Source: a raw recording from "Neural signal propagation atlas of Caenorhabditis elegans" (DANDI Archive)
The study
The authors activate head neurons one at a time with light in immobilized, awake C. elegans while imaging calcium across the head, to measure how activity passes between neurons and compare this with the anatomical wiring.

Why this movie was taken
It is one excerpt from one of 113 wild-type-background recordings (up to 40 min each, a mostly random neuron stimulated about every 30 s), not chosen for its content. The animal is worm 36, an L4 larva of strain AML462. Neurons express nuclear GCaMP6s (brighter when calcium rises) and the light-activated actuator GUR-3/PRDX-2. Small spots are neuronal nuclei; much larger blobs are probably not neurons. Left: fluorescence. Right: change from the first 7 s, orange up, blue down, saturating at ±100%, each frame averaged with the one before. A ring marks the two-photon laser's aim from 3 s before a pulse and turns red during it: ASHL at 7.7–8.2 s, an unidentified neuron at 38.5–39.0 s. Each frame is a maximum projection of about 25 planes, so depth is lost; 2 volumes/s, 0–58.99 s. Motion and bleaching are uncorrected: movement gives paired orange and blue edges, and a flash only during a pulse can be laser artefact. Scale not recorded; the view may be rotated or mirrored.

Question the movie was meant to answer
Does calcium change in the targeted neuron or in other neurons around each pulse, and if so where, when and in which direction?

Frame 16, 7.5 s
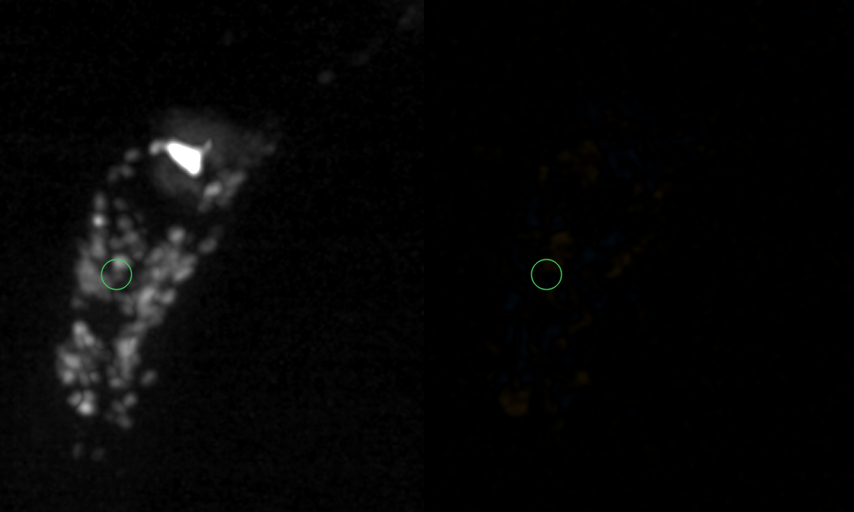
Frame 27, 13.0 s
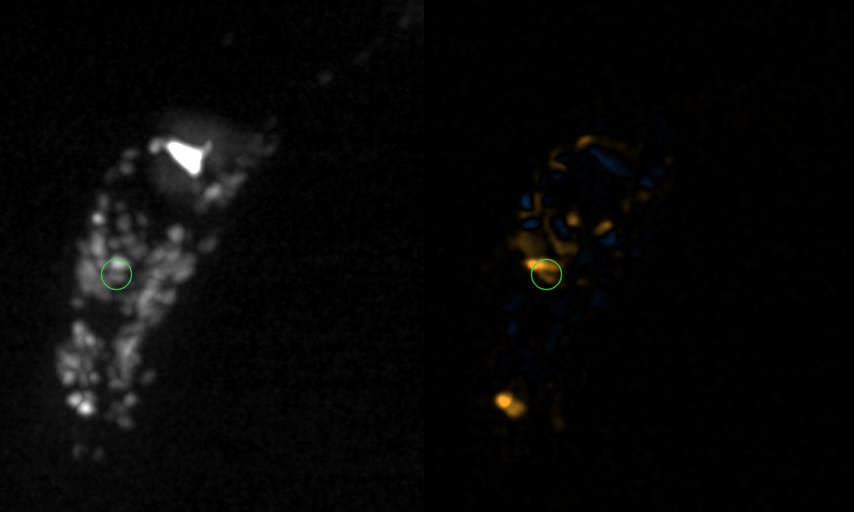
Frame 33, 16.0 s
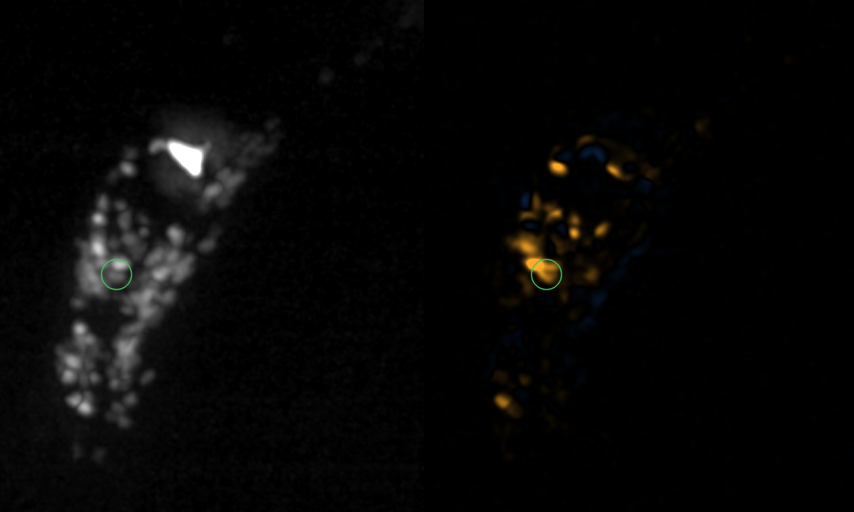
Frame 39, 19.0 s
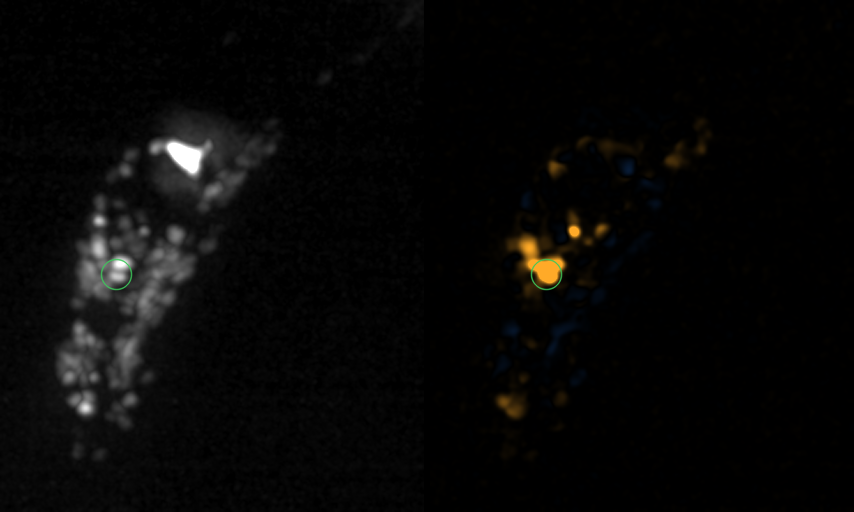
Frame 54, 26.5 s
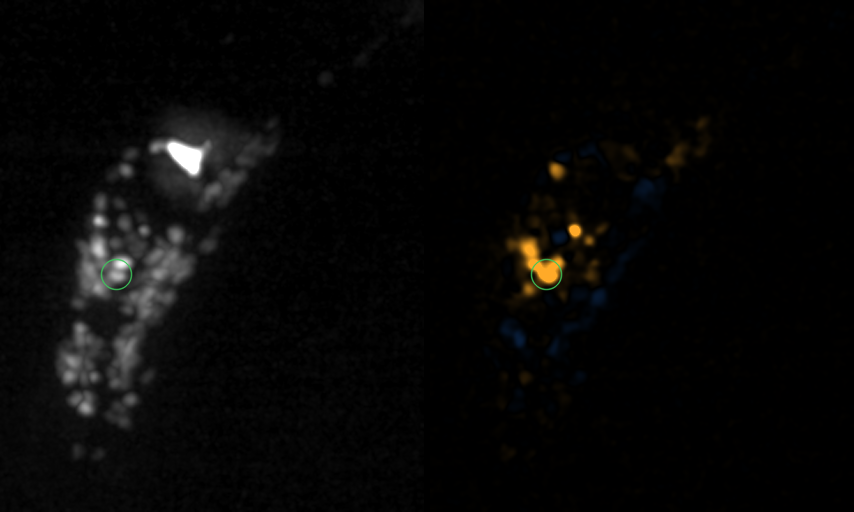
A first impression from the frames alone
A neighbour outside the aim responds 2–4 s before the nuclei inside the ASHL aim. Seen: the nucleus just outside the aim brightens from 9.0 s and is clear at 10.0–11.5 s while the aim interior is still near baseline. The two nuclei inside the aim start only at 11–13 s and climb until 20–22 s. Inference: the early cell may be the neuron actually excited, through an aim offset or the laser's axial spread in a projection that loses depth. Alternatively, ASHL may release transmitter before its own nuclear calcium is visible, or its nucleus may report calcium late. Each reading changes which cell counts as the source of the downstream responses.

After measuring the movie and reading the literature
Neighbour lights up before the laser-targeted nuclei
In the one available trial aimed at the pain-sensing neuron ASHL, a dim cell just outside the aim and a distant cell brightened within about 1.3 s of the pulse, while the two nuclei visible inside the aim climbed slowly and were not clearly above baseline until 4.8 s after it.

The decisive tests cannot be run here: nucleus depth, NeuroPAL identity and repeated ASHL trials are not in these projections. This is one trial, and its cause is untested.

What is seen is firm. After a half-second pulse aimed at the nociceptor ASHL, a dim cell 1.1 ring radii from the aim passes 3 SD at 9.0 s. The two nuclei visible inside the ring pass at 12.5 s and climb for many seconds. Drift is below 0.35 px and the early spot has no matching dark edge. Noise does not explain the gap: cells with the neighbour's time course but the targets' baseline and noise would have crossed at about 9.5 s.

What counts against a true lead is also clear. Slow ramps cross a threshold late. By fitted onset the lower nucleus starts 1-3.5 s after the target's pulse in the widest reading and later than the neighbour in the best fits, while the upper nucleus overlaps the neighbour. The maximum projection matters too: a dim, fast nucleus beneath the upper one would have stayed invisible in 96% of simulations, although one beneath the lower nucleus would have shown.

The pulse leaves a one-frame flash: +85% in the lower nucleus, weaker in the upper (z 1.9), none in the neighbour. Such a flash lies inside the ring in 8 of 11 marked aims. This weakens an aim-offset reading but does not exclude a neurite of the neighbour. A second cell about 130 px away rises with the neighbour, which local spill alone does not explain. Neither cell makes a comparable rise elsewhere in the clip.

Other movies help little. Of 7 other flash-marked targets, 2 are slower than 3 s (AVHL, FLPR), while ASGL takes 0.8 s. An automatic rule found a neighbour leading in 3 of 7 trials, none secure; it missed the ASHL targets and fired in 26 of 90 pseudo-pulse windows.

My best account (about 45%, inferred) is that the aimed cell was hit, its nuclear calcium rose slowly, and two faster cells followed its output. An apparent order is next (25%), then direct excitation of the neighbour (15%) and coincidence (12%). ASER shows that a worm soma can be slower than its axon; an envelope barrier is not supported in hippocampal neurons. The nearest paper is the source, which describes variable autoresponses and neighbour tests; new here is only this trial's order. Nuclear onset order alone should not name the source.

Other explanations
1. The order is only apparent, about 25%: U starts with E and ramps slowly, or the real ASHL is a dim nucleus hidden under U by the maximum projection. For: U latency 1.0 s [0-2.0]; 96% of hidden E-like cells under U never show. Against: one hidden under Lw, where the flash is clearest, would show at 9.5 s.
2. E, or a process of it, was excited directly and the far cell follows. About 15%. For: E is adjacent and fast. Against: no flash in E; the paper reports no activation at a 4 um axial offset and few responses in close neighbours. A neurite without nuclear indicator would not flash, so this is not excluded.
3. Spontaneous event near the pulse. About 12%. For: one trial, no stimulus-free control. Against: neither cell makes a comparable rise elsewhere in 59 s.
4. Motion, or E being an edge of ASHL's own nucleus. Under 3%.
5. Delay at the nuclear envelope alone. Unlikely: not measurable in hippocampal neurons (PMC1950097).

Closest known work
Nearest: PMC10632145 (opened, passages), the source. Same: data, method, variable autoresponses, neighbour-specificity tests. Differs: no neighbour-before-target onset described in what I read. Left as new: this one trial's onset order and the flash used to check the aim.
PMC11228852, TWISP (opened, passages): same strain and actuator; GUR-3-dependent transients have odour-like rise times; stimulating AIYL also activates AIM without a known direct monosynaptic connection. No onset-order analysis in the passages read.
PMC5224993 (opened, passages): ASER calcium is slower in soma (3.7 s) than dendrite (1.4 s) or axon (1.2 s). Same idea of a slow soma; other neuron, sensory stimulus, no downstream cell.
PMC1950097 (opened, passages): no measurable delay across the nuclear envelope in hippocampal neurons; counts against a pure nuclear lag.
PMC9521893 (opened, passages): GUR-3/PRDX-2 sensing; background.
PMC6062085 (not opened; seen in search): model of ASH calcium.

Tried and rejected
- Motion or edge artefact: registration and centroid.
- Aim offset: flash used as an in-frame marker. The +6 counts (z 3.1) at (103,264) in a check lie on the drawn ring, where masked pixels were filled with an all-time mean; the unfilled trace gives +0.9 and (101,263) gives -0.8.
- Noise and projection simulated: noise rejected; hiding under U not rejected, hiding under Lw rejected.
- Frame averaging affects only the right panel; timings come from the left. Excerpting removes earlier and later ASHL trials.
- Pre-pulse start: the far cell reads 58.4 at 7.5 s, 46.5 at 8.0 s, 58.0 at 8.5 s (z 2.4), and E is z 2.7 at 8.5 s; no reliable early start.
- Ramp fits gave pre-pulse onsets for ASGL, ADFL neighbours and the second aim of rec_16073388, so they are not used to order cells there.
- Automatic neighbour-lead count: failed its control and is non-specific.
- Searches found nothing closer.

